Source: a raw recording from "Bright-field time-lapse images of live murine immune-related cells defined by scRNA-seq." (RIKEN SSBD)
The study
The depositors filmed single live mouse cells without labels, isolated each with an automated cell picker and profiled it by single-cell RNA sequencing, which gave its type. One set covers three cell lines (T cell, leukemia, hematopoietic progenitor); the other covers primary blood CD4+ T, CD8+ T and B cells.

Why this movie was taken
It is one of many recordings pairing a cell's bright-field appearance over time with its sequencing-defined type; it was not chosen for an event. This cell was assigned to the T cell line; the three lines were apparently imaged as a mixture (inferred from the file name). No treatment, stimulus or control is recorded; medium, temperature and substrate are unknown. Greyscale transmitted light, Nikon Ti2-E, 20x objective, one focal plane; brightness is optical contrast and depends on focus, not a reporter. 30 frames, 1 min apart, 0 to 29 min. The field is a 32 x 32 µm crop, enlarged 4x (0.08 µm per pixel as shown; original 0.32 µm), with fixed contrast and no frames dropped or averaged. The crop appears re-centred on the cell in each frame, so travel cannot be read, and debris may shift because the crop moves.

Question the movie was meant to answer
What do the outline, surface and internal texture of this cell look like over 29 min, and do they change?

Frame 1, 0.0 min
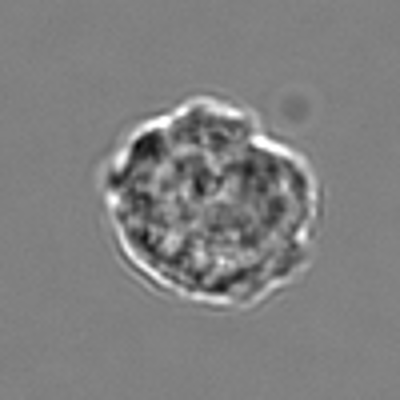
This is a single live mouse cell that sequencing assigned to a T cell line. T lymphocytes usually have a large nucleus in a thin shell of cytoplasm, with mitochondria and vesicles crowded into the remaining space. Beneath the plasma membrane lies a contractile actin-myosin cortex. Where it weakens or detaches, internal pressure can push the membrane out as a bleb; where actin polymerises against the membrane, a ruffle or lamellipodium forms instead. The recording asks how far this surface and interior rearrange over 29 minutes without any recorded stimulus.

At the start the cell is roughly round and about 16 to 17 µm across, larger than a resting blood T cell and in keeping with a growing, cultured line. Its cortex is not uniformly tense: a broad lobe, roughly 7 µm wide, bulges from one side with a sharp notch at its edge, and a lower, angular bulge lies on the opposite side. The lobe contains granular material, so cytoplasm has probably already filled it, but one frame cannot separate a bleb from an actin-driven protrusion. The continuous outline suggests an intact membrane. Densely mottled contents, seen only as refractive contrast, hide any clear nuclear border, so neither nuclear position nor cell-cycle stage can be assigned.

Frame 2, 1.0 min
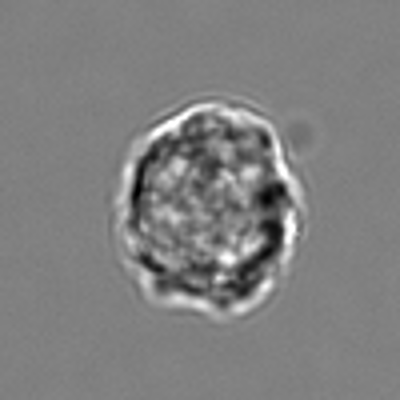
The cell has reshaped its surface within a minute. It is now about 14 to 15 µm wide against 16 to 17 µm before, while its long axis stays near 17 µm. The sharp notch beside the broad lobe has gone, leaving a smoother shoulder, while the opposite end now carries low, shallow bulges. Bleb retraction in other cells takes tens of seconds to a few minutes, as actin and myosin reassemble under the membrane, so cortical contraction at one site and yielding at another would fit this speed. Rolling of a loosely attached cell could also swap the lobes in view, and a smaller outline in one plane does not prove loss of volume.

Inside, a mottled, rounded region is now partly bordered by dark arcs, with the bulges lying beyond them. This may be the nucleus or the dense cell body surrounded by peripheral cytoplasm, but a change of focus or orientation could also produce that border.

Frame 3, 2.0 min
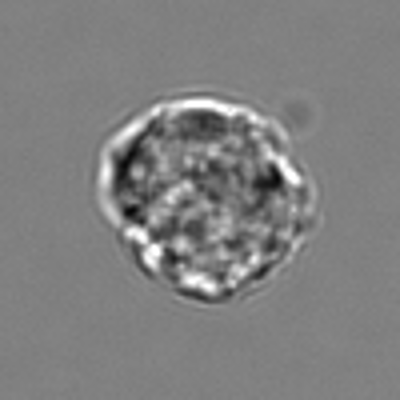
The cell has widened again to about 17 µm while its long axis has shortened slightly to about 16 to 16.5 µm, so it is rounder than a minute ago. This reversal argues against lasting volume loss behind the earlier narrowing and fits a cortex whose tension keeps shifting, or a soft cell turning in view. The low bulges at one end have smoothed away. On one flank a shallow, faint-edged lobe, roughly 5 µm along its base and 1 to 2 µm deep, now lies outside a bright inner line. That line could be the old cortex left behind beneath a detaching membrane, as in a bleb, but a thin actin-driven ruffle or overlapping folds would look similar.

The dark arcs around the mottled interior have broken up, which weakens their reading as a nuclear border. Edge contrast has also reversed along the smoothed end, so part of the cell probably sits at a different height, and tilting or rolling may account for some of the rearrangement.

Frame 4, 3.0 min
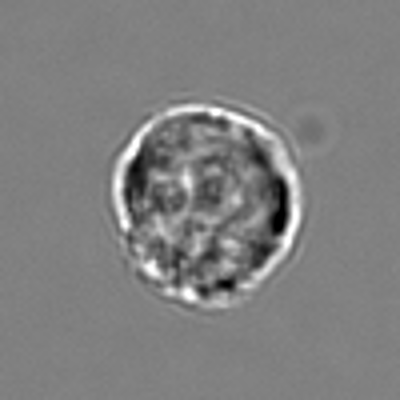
The cell has drawn in its lobed flank and become smoother and more compact, about 15 µm wide against 17 µm a minute ago, while its long axis stays near 16 µm. The shallow lobe and the bright line inside it have merged into one continuous, evenly curved edge. A bleb pulled back by a rebuilt actin-myosin cortex would do this within a minute, but so would a ruffle folding back or the lobe rolling out of view. The width has now fallen, risen and fallen again, so these are probably reversible shape changes, with no sign of steady shrinkage. One end remains uneven, so the smoothing is not uniform.

Inside, the mottling now includes two faint rounded areas, each roughly 2 to 3 µm across, separated by a bright strip. They could be nucleoli, vacuoles or surface folds seen face-on. The dark crescent under the smoothed flank is probably refraction at a steeper edge, so it does not mark a nuclear border.

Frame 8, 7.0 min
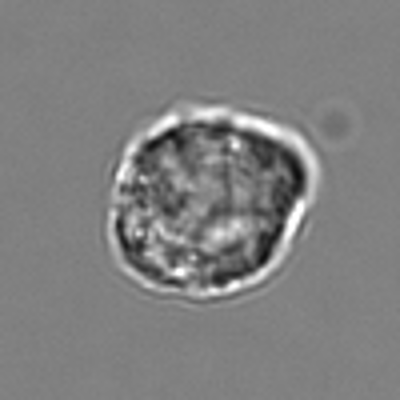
The cell keeps remodelling its surface, with protrusions appearing and smoothing out at different sites. By 4 min one end has a bulge with a shoulder beside it and the other a frayed fringe. By 5 min the fringe has gone and a flank has become indented between two low bulges. The indentation softens, and in the last minute the bulge above it grows into a broad, rounded lobe, leaving the flank below nearly straight. The cell is now about 17 by 15.5 µm, elongated toward the lobe, so shape has changed without clear shrinkage or swelling.

Cytoplasm pushed by cortical contraction into a weaker site would give such a smooth lobe within a minute; actin-driven protrusion remains possible. Bright granules stay mostly on the side opposite the lobe throughout, which argues against extensive rolling and hints at some internal asymmetry, though not established polarity. The two rounded areas noted at 3 min have not persisted, so they were probably transient folds or focus effects and not nucleoli.

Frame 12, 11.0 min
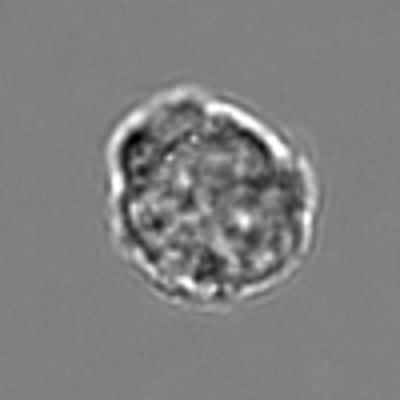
The cell keeps moving its protrusions around its edge. The broad lobe from 7 min merges into a rounded end by 8 min, while the opposite end frays into a granular fringe with a tiny projection. By 9 min a shallow, layered bulge sits on the neighbouring flank, and by 10 min it has smoothed and a faint-edged, granular lobe lies farther round. In the last minute that lobe disappears and a larger one, about 9 µm along its base and 3 µm deep, forms on a previously smooth flank, with a smaller bulge on another side.

The new lobe has a sharp notch and a dark inner arc, as expected if membrane and cytoplasm bulge past a retained cortex, though an overlapping ruffle could look similar. At about 16.5 by 17.5 µm, the cell shows no clear shrinkage.

Bright granules are spread more widely at 11 min but stay weighted toward the side they have favoured since about 4 min, while lobes rise and vanish elsewhere. That argues against extensive rolling and suggests a lasting internal asymmetry, perhaps with the nucleus displaced to the other side, although no nuclear border is visible.

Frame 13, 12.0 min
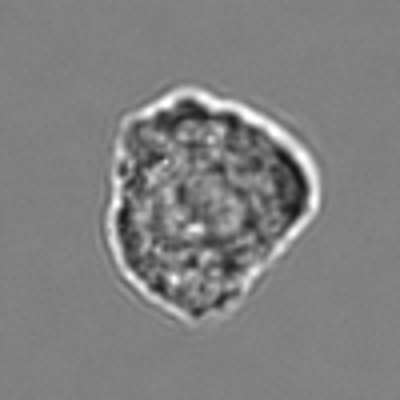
The cell has gone from round with a notched lobe to angular within a minute. The notch and dark inner arc of the 11 min lobe are gone, and only a low peak remains there, as expected if the cortex re-formed under a bleb or a ruffle folded back. The smaller bulge on the neighbouring side has merged into a broad, blunt shoulder. A nearly straight flank, about 7 µm long, runs from it to a newly tapered end with a thin, faint fringe.

Pressure alone tends to make rounded blebs, so the straight flank and tapered end suggest the cortex is pulled taut between sites of actin-driven protrusion or weak attachment; neither is visible directly, and rolling could also reveal a different profile. The cell now measures about 17 by 19 µm, so it has lengthened without shrinking.

Granules are still scattered but remain weighted toward the same side as before. A smoother central patch, roughly 6 µm across, could be part of the nucleus, but its border is incomplete and the rim contrast has changed too, so a focus shift may explain it.

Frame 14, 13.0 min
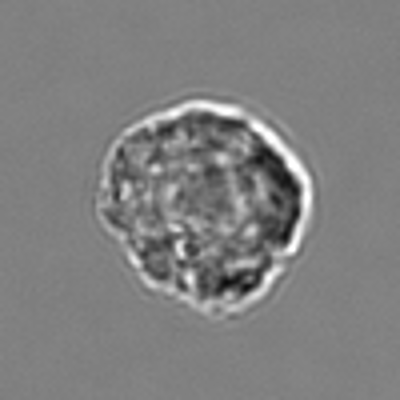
The cell has rounded up again, to about 17 by 17.5 µm from 17 by 19 µm, mainly because its tapered end has blunted and the low peak opposite has flattened. The straight flank has given way to two convex stretches meeting at a sharp notch, with a lobe roughly 6 to 7 µm along its base between the notch and the former tip. Any taut cortex along that flank therefore held for no more than a minute or so. Cytoplasm probably pushed out where the cortex yielded, and the bright streak inside the lobe could be old cortex left behind, though a folded ruffle or rolling could look similar. On the far side, a small, faint-edged protrusion now overhangs a shallow indentation, so retraction and protrusion are occurring at separate sites.

The smoother central patch persists, about 5 to 6 µm across and loosely ringed by bright granules. This modestly strengthens the nuclear reading, but no complete border is visible.

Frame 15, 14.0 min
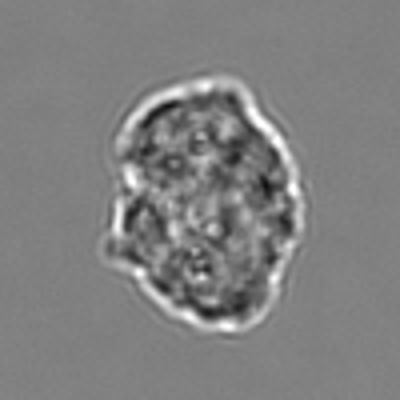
The cell has stretched into its longest shape so far, about 20.5 by 15 to 16 µm against 17 by 17.5 µm a minute ago. Its projected area rises by about 12%, and a body of constant volume would gain most of that by stretching from round to oval, so this looks like redistribution of the same contents, without clear swelling. One end now carries a broad, smooth lobe, roughly 11 µm across its base, set off by a sharp notch on one flank and a shallow shoulder on the other. Cortical contraction around the flanks could push cytoplasm into a weaker end like this, although actin-driven extension or a changed viewing angle remains possible. The two concavities are not opposite each other, so they do not look like a cleavage furrow.

The 13 min notch on the other flank has mostly smoothed out. A small, faint-edged projection, about 1 µm long, sits on the deeply notched flank and may be the earlier one, shifted.

The smooth central patch has given way to mottling and small ring-like spots, probably vesicles or granules at a different focus, so its nuclear reading is weaker again.

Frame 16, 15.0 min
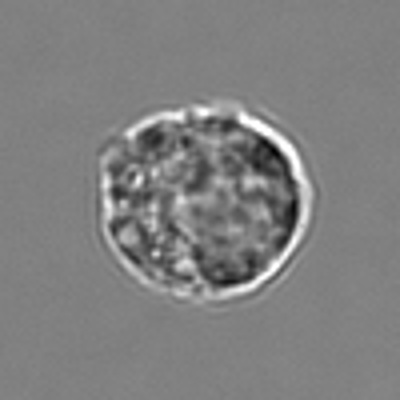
The cell has pulled back from its longest shape to one of its roundest in a minute, about 17 by 15.5 µm against 20.5 by 15 to 16 µm. Its broad end lobe, deep notch and small side projection are gone. Projected area falls back by about as much as it rose a minute earlier, as expected when a stretched cell of steady volume rounds up, so contents have mostly been redistributed. A bleb-like lobe emptying as its cortex rebuilt and contracted fits this speed, as does a retracting actin-driven extension; rolling could contribute.

The interior now looks clearly asymmetric: bright granules and small vesicle-like spots crowd one side, while a smoother mottled region, roughly 8 to 9 µm across, fills much of the other, with a short oblique border between them. The granules are on the side they favoured in earlier frames, so the arrangement has outlasted several rounds of surface change. This is probably an off-centre nucleus with organelles packed beside it, a stronger case than the earlier central patch, although its outline is still incomplete and orientation or focus may have changed. The nucleus-side edge is smooth; a small, faint-edged corner remains on the granular side.

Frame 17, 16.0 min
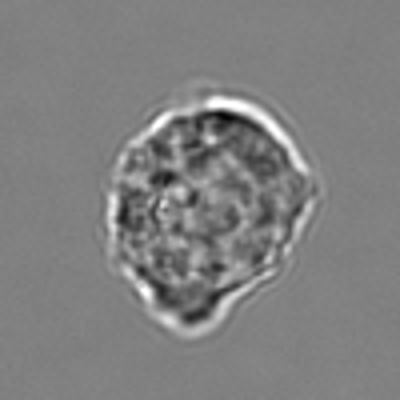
The cell has broken out of its rounded shape again and pushed out a blunt lobe, lengthening to about 19 by 16.5 µm from 17 by 15.5 µm, on roughly the axis it used at 14 min. The lobe, about 7 µm across its base and 3 µm deep, lies near where the oblique internal border met a thin, interrupted stretch of rim at 15 min. That stretch was possibly a weak cortical site, into which contraction elsewhere drove cytoplasm. The middle of the lobe looks smooth, but its fine texture is no weaker overall than elsewhere at the same depth inside the cell, so it gives no firm sign that organelles are excluded, as they might be from a young bleb.

The formerly smooth nucleus-side edge now has a pointed, faint-edged corner, and the flank between it and the lobe is nearly straight with a small overlap. Pressure alone would not readily make such a corner, so a ruffle or fold is likelier there.

The clear division between granules and smoother contents has gone. A smoother patch of about 5 to 6 µm, partly bounded by a bright arc, remains near the centre, so the off-centre nucleus inferred at 15 min is now less secure; rolling or refocusing may have changed the view.

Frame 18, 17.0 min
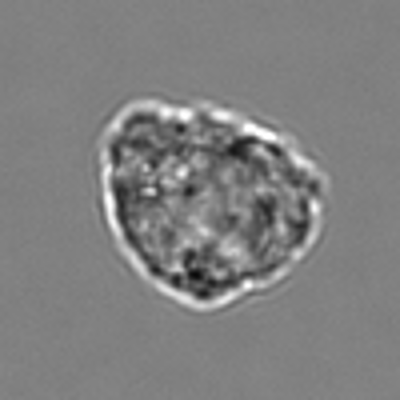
The cell has drawn most of its blunt lobe back in while pushing out a rounded shoulder, roughly 5 µm wide, on the formerly sloping granular side. It measures about 18 by 16.5 µm against 19 by 16.5 µm, so contents were probably redistributed with little net loss. Only a low peak remains of the lobe, now holding dark, granular material. Clearer contents a minute ago and organelles following as it shrinks fit a maturing, retracting bleb, although a change of focus could darken it.

The curved end between the new shoulder and the pointed corner has flattened into a long, nearly straight flank with a beaded rim. A tightening cortex could flatten it and wrinkle surplus membrane into small folds or ruffles. The corner itself persists, blunter, which again favours a fold or actin-supported edge over a simple bleb there.

Bright granules stay clustered near the same side, arguing against a large roll. The bright arc around the central smooth patch is gone, so that patch remains weak evidence for the nucleus.

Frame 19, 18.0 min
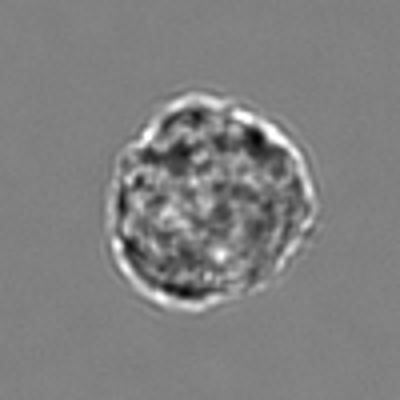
The cell has rounded up again, with the long flattened flank now bowing outward and its beaded rim becoming smoother. It measures about 16.5 by 17.5 µm against 18 by 16.5 µm. Projected area drops modestly, by about 6% or a little more, as expected when a stretched cell rounds, so contents were again probably redistributed without clear volume loss. Cytoplasm could have filled out the flank as local cortical tension relaxed, taking up the small membrane folds.

The granular shoulder has been replaced by a broad lobe, about 7 µm across its base, farther along the same end, with a shallow indentation where the shoulder stood. The blunt corner lies slightly farther round in the same direction, so a partial turn may contribute, but their unequal shifts also require deformation. Beside the corner, a thin, layered edge fits a ruffle or fold. The earlier low peak has rounded off, consistent with completed bleb retraction.

The bright granule cluster is less distinct, and one conspicuous spot lies away from it, although the finer bright grains still lean toward the usual side. Granule position therefore argues less strongly against rolling here. Even mottling leaves the nucleus unidentified.

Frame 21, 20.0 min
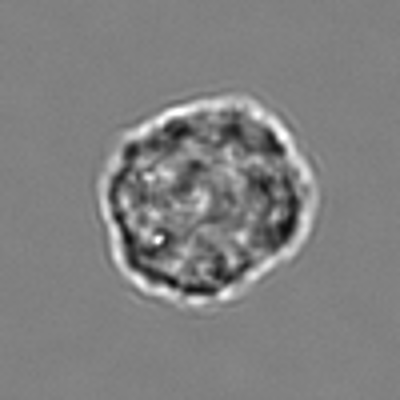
The cell has stretched and then rounded up again, and it keeps using much the same axis. At 14, 16 and now 19 min its long axis lies within about 30 degrees, with the 17 min shape pointing elsewhere in between. A cortex that is repeatedly weaker, or more protrusive, at the same two ends would do this, as would loose attachment at one spot; free rolling would scatter the axis. Even so, no lasting front and rear appear. By 19 min the cell is about 18.5 by 15 µm. The blunt corner and layered edge have smoothed away, while the opposite flank frays into fine ridges beside a broad lobe and the far end tapers to a tiny, faint tip. These ridges could be small ruffles or wrinkled surplus membrane.

By 20 min the ridges, lobe and tip are gone and the cell measures about 17.5 by 17 µm, with no clear volume loss. Several short, nearly straight facets now meet at blunt corners, suggesting many small sites of cortical tension instead of one dominant lobe. The more even, thicker rim is partly a focus effect.

A sharp bright spot with a dark surround is probably a vesicle or lipid droplet. A curved line crosses the interior, possibly a nuclear or surface fold, but no nuclear outline is closed.

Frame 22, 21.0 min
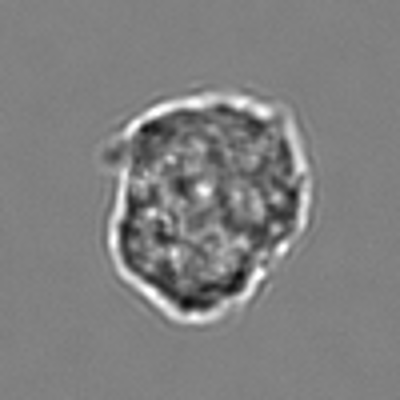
The cell has left its faceted round shape and elongated again, to about 18.5 by 16 µm from 17.5 by 17 µm, with little change in projected area, so it has probably redistributed its contents once more. One end now forms a blunt, rounded lobe, bounded on one flank by an uneven, interrupted stretch of rim. Cytoplasm pushed into a yielding end would fit this, although actin-driven extension or rolling remains possible.

At a shoulder near the other end, the cell carries a new small, dark, faint-edged knob, roughly 2 µm long, beside a flank that has straightened and drawn slightly inward. The knob's contrast differs from the bright rim, so it probably lies at another height. It could be a small bleb, a ruffle tip or a tether of membrane left as the flank retracted; attached debris cannot be excluded.

The sharp spot near the edge and the curved internal line have gone, while a broader bright spot lies near the centre. It may be the same vesicle or droplet moved, or another brought into focus. The line was therefore probably transient and not a stable nuclear border.

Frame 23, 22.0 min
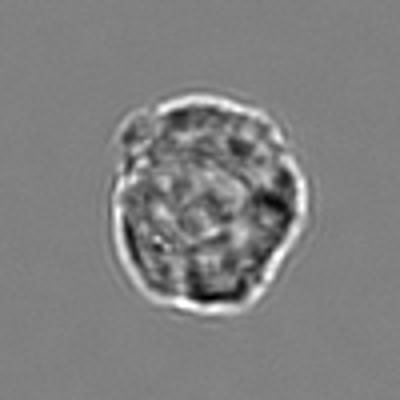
The cell has rounded up again by drawing in its blunt end, now about 17.5 by 15.5 µm against 18.5 by 16 µm. The uneven, interrupted rim beside that end has become a continuous, nearly straight flank, as expected if the cortex re-formed and tightened there. The projected area is a little smaller, but similar dips have reversed before.

At the shoulder that carried the dark knob, the cell now has a faint-edged, granular lobe, roughly 5 µm along its base and 2 µm deep, outside a broken line of bright spots. The knob may have broadened into a bleb or ruffle, making loose debris less likely, though partial rolling could reveal a different fold. The broken line could be retained cortex or overlapping membrane.

Curved arcs now partly enclose a smoother central region, with darker patches toward the edge. This could be a nucleus surrounded by cytoplasm, but the arcs do not close and earlier ones were transient. The broad bright spot has gone from view.

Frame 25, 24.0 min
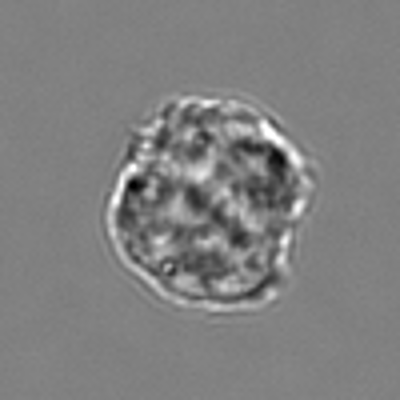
The cell has gone through another stretch and rounding, yielding at both ends at once and then tightening. By 23 min it reaches about 19.5 by 15 µm, along nearly the same axis as at 14, 16, 19 and 21 min. It has been long at 19, 21 and 23 min and rounder at 20, 22 and 24 min, a swing so close to the 1 min sampling that its true period cannot be read. The granular lobe has merged into a broad end lobe, with a sharp notch at its base. A shallow, faint-edged cap bulges beyond a dark inner line at the opposite end, as in a bleb lifting off retained cortex, though a ruffle could look similar. The straight flank beside it has frayed, so any cortical tightening there was brief.

By 24 min the cell is about 17.5 by 16.5 µm, with no clear volume loss. Beaded folds now roughen the notch region, perhaps surplus membrane gathered as the lobe retracted. The cap has become a smoother rim, while a small bulge forms on the flank above a drawn-in stretch.

A tiny ring-like spot, probably a vesicle or lipid droplet, stays on one side throughout, arguing against a large roll. The arcs seen at 22 min are gone, so they were weak evidence for a nucleus.

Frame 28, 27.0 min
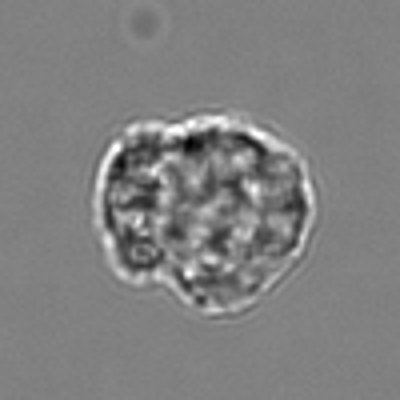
The cell has stretched, rounded up and then thrown out a broad lobe to one side, which turns its long axis roughly at right angles to the one it had used since 14 min. By 25 min it reaches about 19 by 15 µm on the old axis, with beaded folds on one flank and a faint tip. By 26 min it is nearly round, about 16 by 16.5 µm, with a thin, layered cap outside a dark inner arc, as in membrane lifting off cortex or an overlapping ruffle. Its projected area dips by about 9% and recovers a minute later, so it has not lastingly shrunk. By 27 min the cap is gone and the lobe, roughly 12 to 13 µm across and 5 µm deep, stands on a previously smooth side.

A notch about 1 µm deep marks one side of the lobe's base and a shallower one the other, as expected if cytoplasm bulges past an edge of retained cortex. The base is only about 0.5 µm narrower than the lobe, so this is a notched bulge and not an established cleavage furrow. The lobe is already packed with dark granular material and a 2 µm ring, probably a vesicle, whereas the rounder body, partly edged by a bright arc, may hold the nucleus. Bright spots stay on the same side through 26 min, so rolling alone is an unlikely explanation up to then; a partial turn may contribute to the 27 min view.

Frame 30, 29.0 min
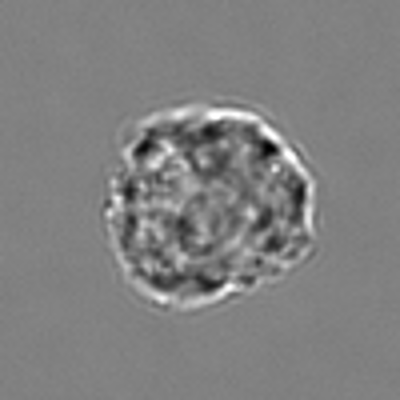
The cell has smoothed away the notches at the lobe's base within a minute, so they were probably a brief feature of a bulging cortex and not a cleavage furrow. By 28 min the lobe and body form one oval, about 18 by 15 µm, still lying along the 27 min axis, with just a small break in one flank's rim. The cortex at the base probably relaxed or was rebuilt as lobe and body merged; partial rolling could add to the smoothing.

By 29 min the cell is rounder, about 16.5 by 16.5 µm. The former lobe side now frays into fine beads, perhaps surplus membrane folded into small ruffles, while a thin, faint-edged granular wedge, about 7 µm long, lies on the opposite flank and could be a ruffle or low bleb. Bright granules no longer favour their former side consistently. Curved arcs partly enclose a central region, possibly the nucleus, but such arcs have been transient before.

Over 29 min the cell has kept remodelling its surface without a lasting front, division or clear shrinkage. This reversibility argues against advanced apoptosis, although blebs and actin-driven protrusions remain indistinguishable without a label.

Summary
This T cell line cell continually reshapes its surface, most likely because its contractile actin-myosin cortex varies in strength from place to place. Where the cortex yields, pressure probably pushes cytoplasm outward as a bleb, and rebuilt cortex pulls it back; in other cells retraction takes about 1 to 2 min [PMC4632591]. Ruffles or folds may account for the thin, angular or beaded edges. From 0 to 11 min, lobes appeared and smoothed at different sites, with a broad lobe at 0 min, another by 7 min and a notched one at 11 min. From 12 min, whole-cell stretching and rounding became prominent. The cell reached about 20.5 µm long at 14 min and was compact by 15 min, then lengthened again at 16, 19, 21, 23 and 25 min, each time along nearly the same axis. At 27 min a broad lobe with a notched base turned the long axis roughly at right angles, and the notches were gone by 28 min. Projected area rose and fell with length, as expected for a steady volume. At 29 min the cell was again about 16.5 µm across. It showed no division, lasting front or clear shrinkage.

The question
The movie answers the question partly. The outline clearly changes: the cell is lobed at 0 and 11 min, smooth and compact at 15 min, elongated at 21 min and rounded again at 29 min. Its surface alternates between smooth edges, notches, thin caps and beads, often within a minute. The interior stays densely mottled, but fine bright granules favour one side for most of the first 20 min, most clearly at 15 min, and less consistently later. Other internal changes are less certain, because rolling and focus alter them too. The nucleus never shows a stable closed border, and blebs cannot be separated from actin-driven protrusions. One cell cannot establish a T cell line signature: of two other cells of this line filmed the same way, one stayed nearly round. Their outlines changed by about 4% and 10% of cell area per minute, against 15% here and 8% in one leukemia-line cell, although focus differs between recordings.

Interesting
1. The six main stretches from 14 to 25 min share an axis to within about 30 degrees, and from 19 to 26 min the cell is long in one frame and rounder in the next. Cortical contractility may oscillate about two persistently weak ends, or a small attachment may fix the direction. I am moderately confident about the axis but not about a rhythm, since 1 min sampling could distort a faster one. Imaging every few seconds with actin and myosin reporters, with and without a ROCK or myosin inhibitor, and with a view of contact sites, would test it.

2. Granules kept to one side while lobes came and went around the edge. An off-centre nucleus with organelles beside it could explain this, so the interior may be more stable than the surface. Confidence is moderate, because focus and tilt also shape the texture. Nuclear and mitochondrial dyes in 3D would settle it.

3. The cell formed a broad lobe with a notched base at 27 min and smoothed the notches within a minute. The base was hardly narrower than the lobe, so a brief local cortical failure is likelier than failed cytokinesis, with moderate confidence. Labelled myosin, anillin and DNA would distinguish the two.

